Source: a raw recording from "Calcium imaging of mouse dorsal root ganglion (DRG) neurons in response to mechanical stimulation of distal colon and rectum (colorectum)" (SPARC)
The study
The authors image whole DRGs kept ex vivo and still connected to the colorectum, to characterise how colorectal sensory neurons respond to mechanical and chemical stimuli and where they lie in thoracolumbar and lumbosacral ganglia.

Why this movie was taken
It is one of many recordings collected across mice, ganglia and stimuli, not chosen for what it shows. It is an L6 DRG from a male mouse, 17.2 weeks, saline group. The file name indicates mucosal shear, fluid flow along the colorectal lining (20-30 ml/min in the study); onset times are not recorded. VGLUT2 sensory neurons express GCaMP6f (brighter when calcium rises). Widefield. Only a small share of a ganglion's neurons serve the colon. Top: fluorescence as deposited, reduced in size. Bottom: the same field aligned, showing each spot's rise over baseline relative to its surroundings (black none, white 4%), lightly smoothed; it hides field-wide changes, and movement, focus shifts, debris or dust can light it up. 175 frames, one in 12 kept, so brief events can be missed; about 35 s, timed from this mouse's other recordings. Scale not recorded.

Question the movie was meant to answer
Do any neurons in this ganglion change calcium during the recording with mucosal shear, and if so where and when?

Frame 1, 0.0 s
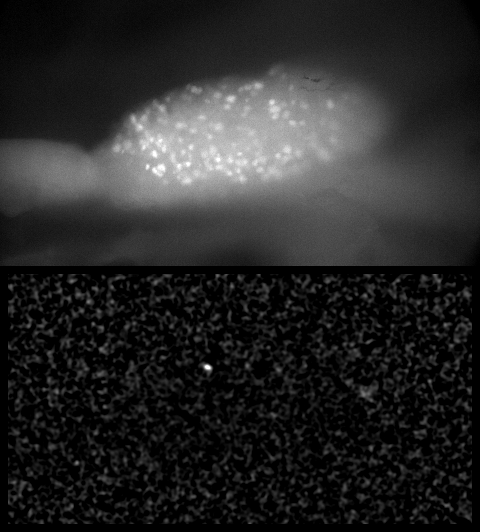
This L6 ganglion houses the cell bodies of sensory neurons, each with one axon branch running to peripheral tissue and another to the spinal cord. VGLUT2 neurons packed near its surface appear as bright round somata, while out-of-focus cells and fibres add the haze. The thick trunk beyond its tapered end is a nerve or root, carrying axons.

When flow shears the colorectal lining, mechanically gated channels in sensitive endings should depolarise them. Spikes then travel to the ganglion, and where they invade the soma, voltage-gated calcium channels open and GCaMP6f brightens. Resting brightness mixes reporter level, resting calcium and focus, so bright cells are not necessarily firing. Since few neurons here serve the colon, a response should be sparse.

The ganglion is mostly quiet now, except for one compact, soma-sized spot well above baseline near its upper margin, toward the trunk end. This is probably a single neuron with raised calcium, already active as the recording opens. With flow onset unknown, it could be firing spontaneously or responding to shear. A fainter, diffuse patch at the opposite, blurrier end has no clear soma outline, so slight movement or focus change explains it as well as deep activity does.

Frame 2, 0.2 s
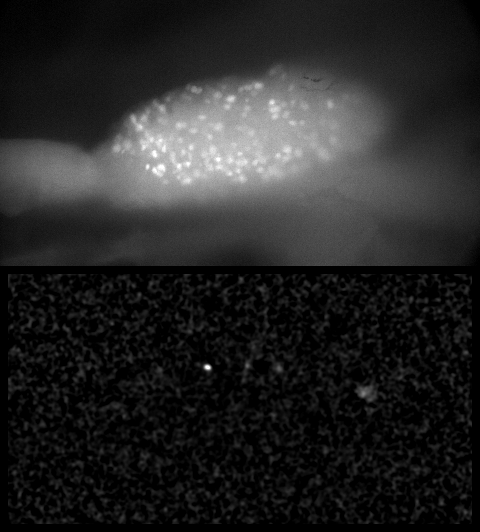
The same neuron near the upper margin keeps its calcium high, with its compact spot unchanged in place and still near the top of the scale. In 0.2 s this is expected: somatic calcium is cleared, and GCaMP6f releases it, over hundreds of milliseconds or longer, so a soma that fired just before the recording would still glow without new spikes. Persistence therefore does not separate ongoing firing from a decaying response, nor tie it to shear.

The diffuse patch at the blurrier end is somewhat stronger and stays put, which modestly favours a deep neuron whose light is spread by scatter and defocus. It remains wider than a sharp soma, so a focus shift is still possible. Two much fainter spots now appear between these sites, one beside a cluster of bright somata; they barely exceed background and need to persist before counting as neurons. Most of the ganglion shows no local calcium rise.

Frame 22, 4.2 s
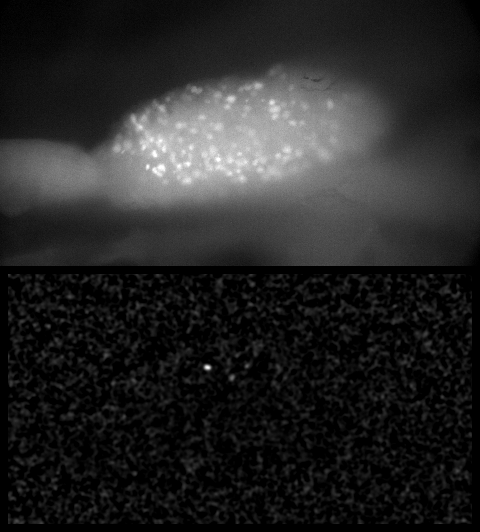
The neuron near the upper margin keeps its calcium high for about four seconds, fluctuating at roughly 6-11% above its own lowest level while staying compact and in place. GCaMP6f in sensory somata usually returns to baseline within 1-2 s after a spike (PMC6513768), so a brief burst before the recording should have decayed by now. Repeated firing is more likely, and the fluctuation argues against a fixed speck.

Farther along that margin, away from the trunk, a compact body that could not be told from the haze at the start brightens steadily from about 1.5 s and is distinct by 4.2 s, although the local-rise display does not register it. It may be a neuron accumulating calcium, or fluorescent material coming into place there.

The diffuse patch at the blurrier end fades and is gone by 4.2 s, and a similar soft patch comes and goes along the opposite, lower margin. The ganglion holds its position throughout, so sideways movement explains neither well. In other recordings of this ganglion at a different focal level a compact neuron responds at the first site, so a deep, out-of-focus neuron is plausible there. A weak spot appears beside the active neuron from 4.0 s; nothing yet marks shear onset.

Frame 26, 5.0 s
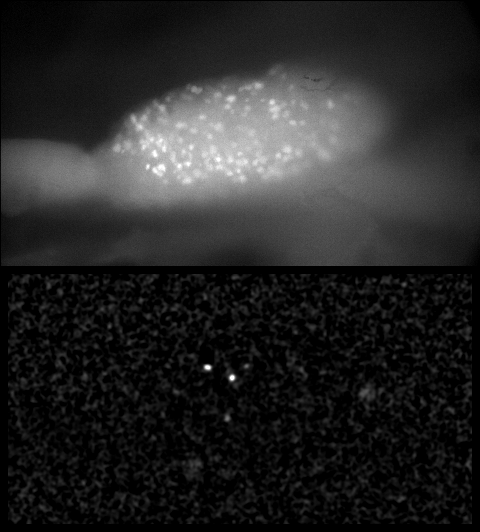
A second neuron is now recruited next to the one that was already active. Its weak spot, which began at 4.0 s, climbs step by step and is compact and near the top of the scale by 5.0 s. GCaMP6f typically rises within about a tenth of a second after a single spike, so this climb over about a second probably reflects calcium building up through a spike train. A third, fainter soma-sized spot comes up at 4.8-5.0 s deeper in the cell-rich body.

The whole ganglion, motionless until now, shifts by a small fraction of a soma's width from about 4.6 s. In another flow recording of this ganglion the tissue shifts at the same time, so fluid probably began to move through the attached colorectum near then. The shift does not create these rises: the second neuron starts slightly before it, and the spots are confined to single cells. Near-synchronous recruitment of two neurons around a probable flow onset suits a shear response, although the second neuron's slightly early start leaves coincidence possible.

The first neuron stays high, as does a dim spot beyond the second. Diffuse patches at the blurry end and lower margin return weakly as the tissue shifts, so movement may contribute to them.

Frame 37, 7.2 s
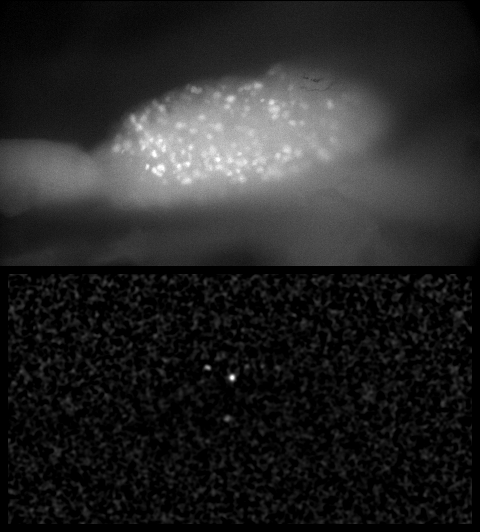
The first neuron, nearer the upper margin and trunk end, now loses calcium while the neuron recruited beside it stays near the top of the scale. Apart from a small dip at 5.8 s, the first stays bright until 6.4 s, then dims through 6.8 s and is weak by 7.2 s. Its spike train has probably slowed or stopped, letting pumps and exchangers clear calcium faster than it enters. Display clipping could hide an earlier start to the fall. The neighbour's steadiness makes a shared focus shift unlikely.

The third, deeper spot persists in every frame, strongest around 5.2-5.6 s and somewhat fainter since, so it is probably a real neuron whose response adapts after its onset. The dim spot beyond the second neuron weakens but does not vanish, while the diffuse patches fade.

Still farther along the margin, the compact body that emerged from the haze stops brightening at about 6 s, by now nearly a fifth brighter than its surroundings. If it is a neuron, this is among the strongest calcium rises so far, but it began well before the ganglion shifted at 4.6 s, so shear is an unlikely trigger.

The neurons' differing time courses suggest separate firing patterns. Shear could drive the second and third, but the first neuron's activity preceded theirs.

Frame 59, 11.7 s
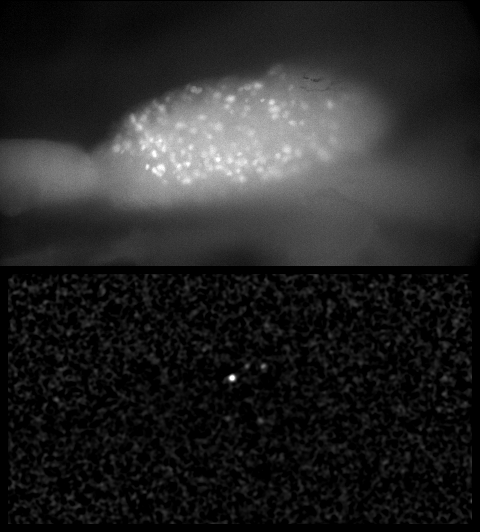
The second neuron stops and then restarts. Its calcium falls through 8.0 s to a low level at 8.7-9.1 s, recovers from 9.3 s, and stays near the top of the scale through 11.7 s. This suggests a pause of a second or two in its spike train, long enough for calcium to be partly cleared before firing refilled it.

The first neuron sinks close to background by 8.7 s, rebounds to a peak at 9.5 s and fades again by 10.9 s, as a short burst would. The two dip and recover close together, which could reflect shared input, but the third neuron holds a modest rise throughout, arguing against a general focus loss, and the later divergence of the first two points to separate firing.

Beyond the second neuron, the dim spot continues weakly. The compact body farther along the margin stays bright without any pause; its apparent recurrence on the local-rise display is mostly noise around a steady level. A cell that fires in bouts should fluctuate, so steady firing, very slow clearance or a fluorescent particle are the options. A faint spot deeper in the ganglion is clearest at 11.7 s and unconfirmed.

The tissue has stayed in its shifted position, so flow is probably still running, and the second and third neurons remain active in it.

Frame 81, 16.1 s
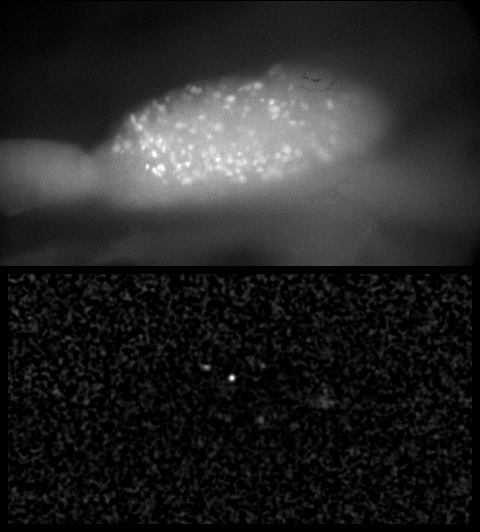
The second neuron goes through another pause and restart. Its calcium stays near the top of the scale to 13.3 s, sinks to a low level by 15.5 s, then recovers within about 0.6 s. A fall over about two seconds with a faster return suits clearance after spiking slows, then a new burst. The first neuron fires a weak burst around 14.1 s, just as its neighbour is falling, is lost by 15.3 s, and returns modestly at 15.9-16.1 s as its neighbour recovers. The cells therefore coincide only part of the time, which favours separate firing with some shared drive at most.

The third, deeper neuron does the opposite, peaking at 14.7 s and fading by 16.1 s, so uniform focus loss cannot explain both. During the pause a soft patch appears toward the blurrier end, but nearer the ganglion's middle than the opening patch, so it is a separate site; it may be a deep neuron or a local focus change.

The compact body along the upper margin stays bright and unchanging, and the unconfirmed deeper spot keeps recurring near the detection limit, so it may be a neuron. Activity remains sparse and intermittent, with the tissue still in its shifted position.

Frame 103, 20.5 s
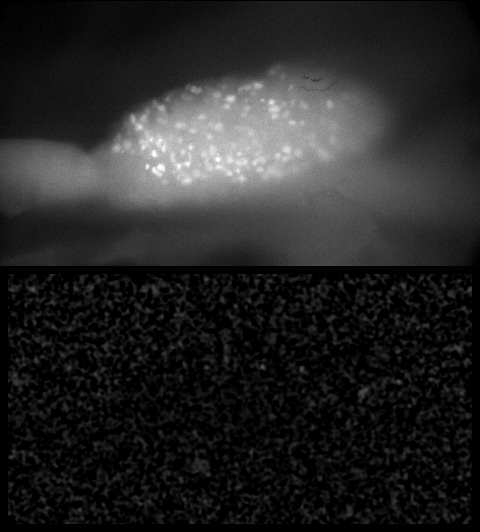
The second neuron now stops firing while the first continues in short bursts. The second's calcium is still high at 16.9 s, about half the top of the scale at 17.5 s, and near background by 18.5 s, so spiking probably stopped and clearance outpaced entry. As it falls, the first neuron fires a distinct burst peaking at 17.1-17.3 s, is lost by 18.3 s, and fires another at 19.7-20.3 s. These opposite changes in cells that lie close together argue against a shared focus shift and against one common input switching off both.

The third neuron sinks to a weak, irregular signal and the deeper recurring spot fades after 16.9 s. A faint spot trunkward of the first neuron around 17.5 s does not persist. The compact body along the upper margin stays bright.

The ganglion keeps its shifted position, so flow is probably still running. If so, the second and third neurons have wound down during continued shear, as adapting mechanosensitive endings could do, although a spontaneous pause is not excluded. The soft patch nearer the middle fades while the original one at the blurrier end returns by 20 s; they are two sites, not one that moves.

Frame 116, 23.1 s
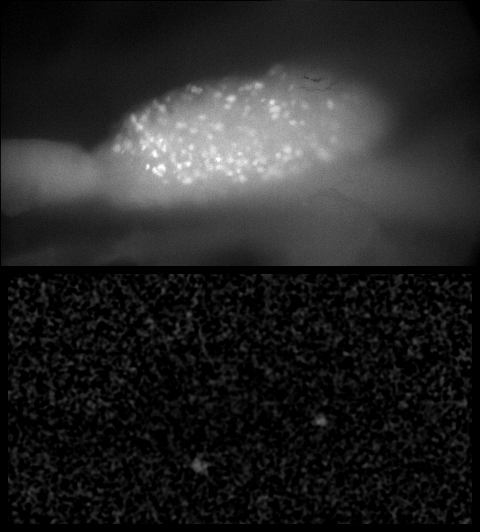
The second neuron stays silent, now for more than four seconds, outlasting its earlier pauses, and the first shows nothing after its burst ends near 20.5 s. The drive to the second has probably ended or weakened.

Calcium appears to rise elsewhere instead. A compact spot comes on by 22.3 s and holds through 23.1 s, at a modest level, over a blurred soma on the lower side toward the blurrier end. This is probably another neuron starting to fire. A fainter spot over a nearby group of somata, between about 20.9 and 21.7 s, fades before it can be confirmed.

The patch along the lower margin strengthens by 20.9 s, peaks near 21.9 s and then persists at a lower level. That makes a deep neuron plausible, but it lies over haze without a clear soma, so a local focus change remains possible. The tissue shows no new lasting displacement here, so the lower-side rise is not readily explained by movement, and its late start fits no flow onset.

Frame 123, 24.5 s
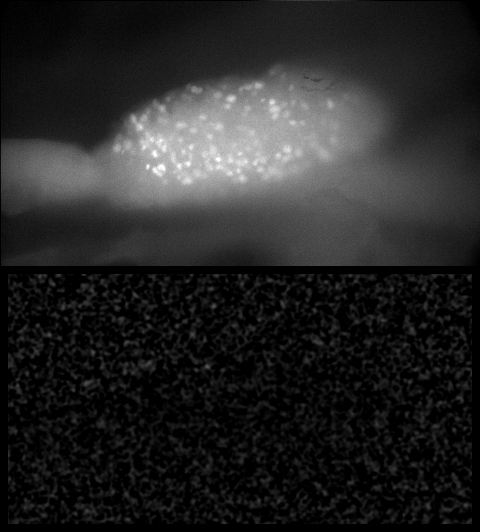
The first neuron, silent for about three seconds, fires a brief burst from exactly its earlier place near the upper margin. Its spot is faint at 23.5 s, peaks at 24.1 s and is weak again by 24.5 s. That rapid rise and fall suits a few spikes followed by prompt calcium clearance, like its bursts during the previous ten seconds and unlike its sustained activity at the start. The second neuron stays silent, so the two no longer share their timing.

The presumed neuron on the lower side toward the blurrier end fades through 24.1 s to background by 24.5 s, while the lower-margin patch fades over the same period. Their firing could have stopped, but such parallel fading at separated, blurred sites also fits a small focus change, so I hold both as neurons less firmly than at 23.1 s. No group of neurons rises together to mark shear.

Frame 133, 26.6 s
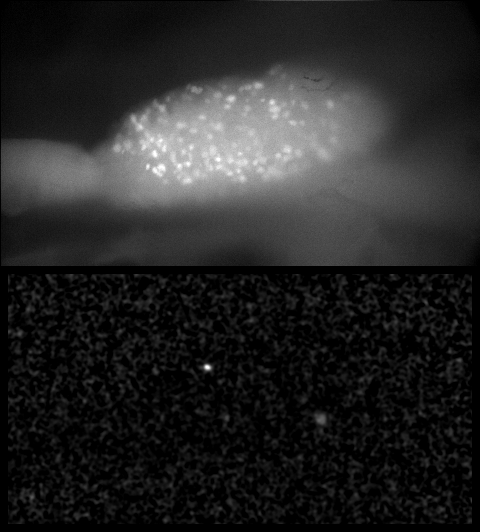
The first neuron is active again, with its calcium building through small bursts into a much stronger rise. Its spot stays in one place, peaks at 25.1-25.4 s, sinks to about half that by 26.0 s without reaching background, then climbs to near the top of the scale at 26.6 s. Spikes probably came in sparse groups that calcium clearance largely offset, until denser firing made entry outpace it. The second neuron remains silent.

The presumed neuron on the lower side toward the blurrier end also returns, barely visible from about 25.9 s and modest by 26.6 s. This time the lower-margin patch does not rise with it, which restores confidence that it is a neuron. The tissue makes no lasting displacement before 26.6 s, so neither rise is a simple movement effect. The two rises overlap and could share an input, but they start at different times and long after the ganglion's early shift, so they do not mark a flow onset.

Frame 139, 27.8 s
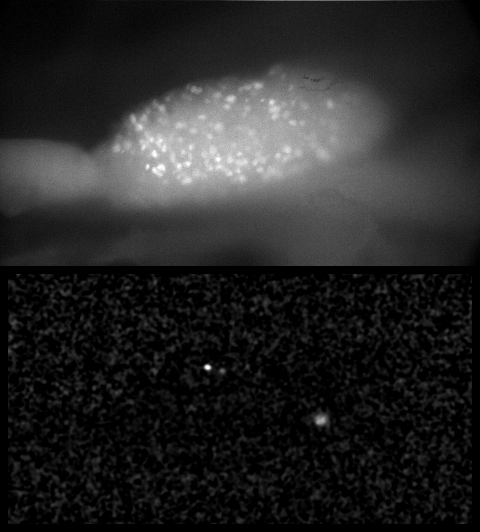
Several neurons are active together. The first neuron, near the upper margin, keeps its calcium near the top of the scale throughout these 1.2 s, so spikes are probably refilling calcium as fast as pumps clear it, unlike its earlier sparse bursts. Clipping hides any further climb.

Beside it, on the side away from the trunk, a weak compact spot emerges at 27.2-27.4 s and is clearer by 27.8 s. It lies about halfway between the first and second neurons, so it is a different cell. Farther along the margin, the dim small soma seen early in the recording brightens modestly again.

The presumed neuron on the lower side toward the blurrier end strengthens gradually over its blurred soma, while the lower-margin patch stays absent, so accumulating calcium is more likely than movement. A faint spot deeper in the ganglion rises at 27.2-27.4 s and weakens without vanishing.

The whole ganglion shifts again just after 26.6 s and starts to drift toward its opening position. Another flow recording of this ganglion shifts at nearly the same time, so flow probably stopped or changed here. Rises in several cells around it could reflect the falling shear or pressure, although the first and lower-side neurons began shortly before, so it cannot have triggered them.

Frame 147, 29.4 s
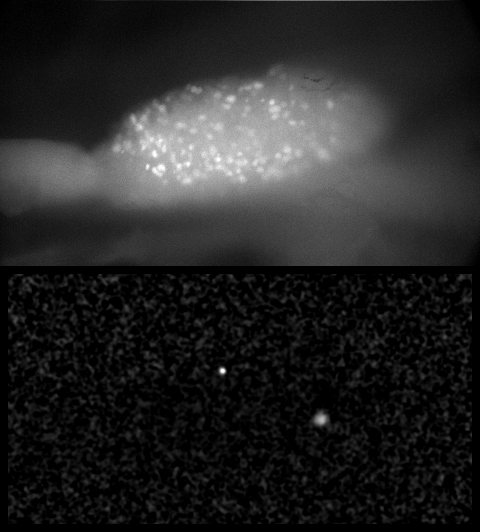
Two neighbouring neurons near the upper margin swap activity. The first stays near the top of the scale to 28.2 s, drops sharply by 28.6 s and is weak by 29.0 s. Its spike train has probably stopped, leaving pumps and exchangers to clear most of the calcium in about a second. The new cell between it and the second neuron's position, weak until 27.8 s, jumps by 28.2-28.4 s and is near the top of the scale by 29.0-29.4 s, as denser firing would produce. Opposite changes so close together, while resting somata hold their places, argue against shared movement or focus change and for separate firing. The second neuron itself remains silent, so this is not the opening pair returning.

The presumed neuron on the lower side toward the blurrier end keeps its raised calcium throughout, making brief movement less likely. The faint spot deeper in the ganglion lingers to about 28.8 s and then fades. The tissue settles slowly after its shift. If that shift marks the end of flow, the new cell's main firing comes after the shear rather than during it, although this timing is inferred.

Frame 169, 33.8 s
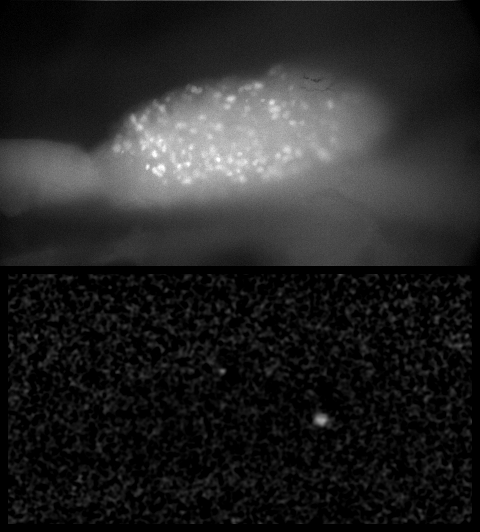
The neuron on the lower side toward the blurrier end loses much of its calcium and then regains it. Its signal falls from 29.4 to 30.8 s, recovers slightly at 31.4 s, reaches its lowest at 32.2-32.4 s while still above background, and climbs to a strong level by 33.8 s over the same blurred soma. Firing probably slowed enough for clearance to dominate, then resumed.

The neuron beside the first also winds down, from the top of the scale to less than half by 30.6 s. It rebounds at 32.6-33.2 s, as a short burst would, but fades again by 33.8 s while the lower-side neuron is still rising. The shared decline and partial recovery could mean common input, but this divergence favours separate firing. The first neuron gives only a weak flicker at 32.8-33.2 s, and the second stays silent.

The tissue is still and close to its opening position, so flow has probably ended. Activity nevertheless continues in a few cells, which could be an after-response, colonic contraction or spontaneous firing.

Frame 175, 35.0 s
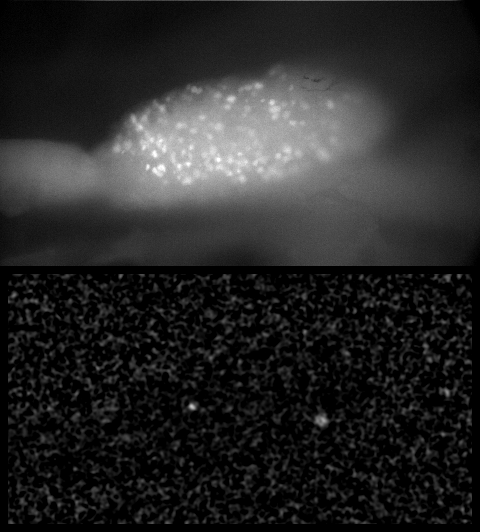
A neuron deeper in the cell-rich body starts to fire as the recording ends. Its compact spot is faint at 33.8-34.0 s and climbs to a strong level by 34.8-35.0 s without moving. A rise spread over more than half a second suggests calcium accumulating through a spike train. It lies well trunkward of both the third neuron and the other recurring deep spot, at the site that lit faintly around 27.2-28.8 s, so it is a separate cell.

Meanwhile the neuron beside the first clears its residual calcium to a low level by about 34.4 s, so one cell falls silent as another starts, which shared movement explains poorly. The lower-side neuron stays raised, slightly weaker at the end, although the last frame is noisier.

Over the whole recording a small set of neurons changes calcium, mostly near the upper margin, with a few deeper or on the lower side. The second and third rose close to the ganglion's shift at 4.6 s, the best available sign of flow onset, so shear plausibly drove them. The first was already active, and the late deep neuron began long after the ganglion shifted back, so for these spontaneous firing or other colonic input fits at least as well.

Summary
A DRG soma reports spikes that invade it: calcium channels open, GCaMP6f brightens, then pumps and exchangers clear the calcium. Here a few neurons fired in bouts while most stayed quiet. The first, near the upper margin, was active at 0 s, faded by 7.2 s and then fired short bursts, including during the second's silence. A second rose beside it at 4.0-5.0 s and cycled through pauses until about 18 s; a third, deeper one rose at 4.8-5.2 s and declined slowly. From about 26 s the first and a lower-side neuron rose strongly, then a new neighbour between the first and second. A separate deep neuron rose at 34.2-35.0 s.

The ganglion itself shifted slightly at 4.6 s and back from about 26.7 s. Another flow recording of this ganglion does nearly the same, so flow probably ran between those times. A compact body farther along the upper margin appeared from the haze over 1.5-6 s and stayed bright; it is absent from three other recordings of this ganglion and may not be a neuron.

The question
Yes, about seven neurons change calcium convincingly. Four lie near the upper margin: the first (0.0, 27.8 s), the second (7.2 s), the neighbour between them (27.8, 29.4 s) and a dim one farther along (5.0 s). Two lie deeper in the cell-rich body (7.2 and 35.0 s), and one on the lower side toward the blurrier end (27.8, 35.0 s). The frame at 20.5 s shows a lull in most of them.

Shear is a plausible cause for the second and third, which rose within half a second or so of the inferred onset. The second also rose at about 5 s in the other flow recording. Both responded in recordings labelled as probable distension, the second dipping between steps, so they probably serve the colorectum. Cells responding to both flow and distension are a known L6 class (PMC6513768). This is not proof: flow timing is inferred, the second neuron began slightly before the shift, and a pressure change could also have driven it. The first neuron was active beforehand, and the late rises began too late to mark onset. Brief events may be missed.

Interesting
1. The first neuron fell silent repeatedly and returned in exactly the same place. In a distension recording it rose late and stayed high to the end, so it may carry outlasting activity into this one if that came just before. Bursting endings, colonic contractions or spontaneous firing are alternatives. I am confident of the recurrence, not its cause. Repeated timed flow, no-flow controls and colonic pressure recording would separate these.

2. Several neurons rose around the second shift, near 26-28 s, some starting just before it. Falling shear, a pressure change or coincidence could explain this; confidence is low. A logged flow signal would test it.

3. Active neurons near the upper margin lie close together yet often take turns. Strong coupling through satellite glia is unlikely, and no neuron was dye-coupled in 3-month-old mice (PMC9916822). A shared target region, chance or better focus there are possible. Retrograde tracing from the colorectum would test this.

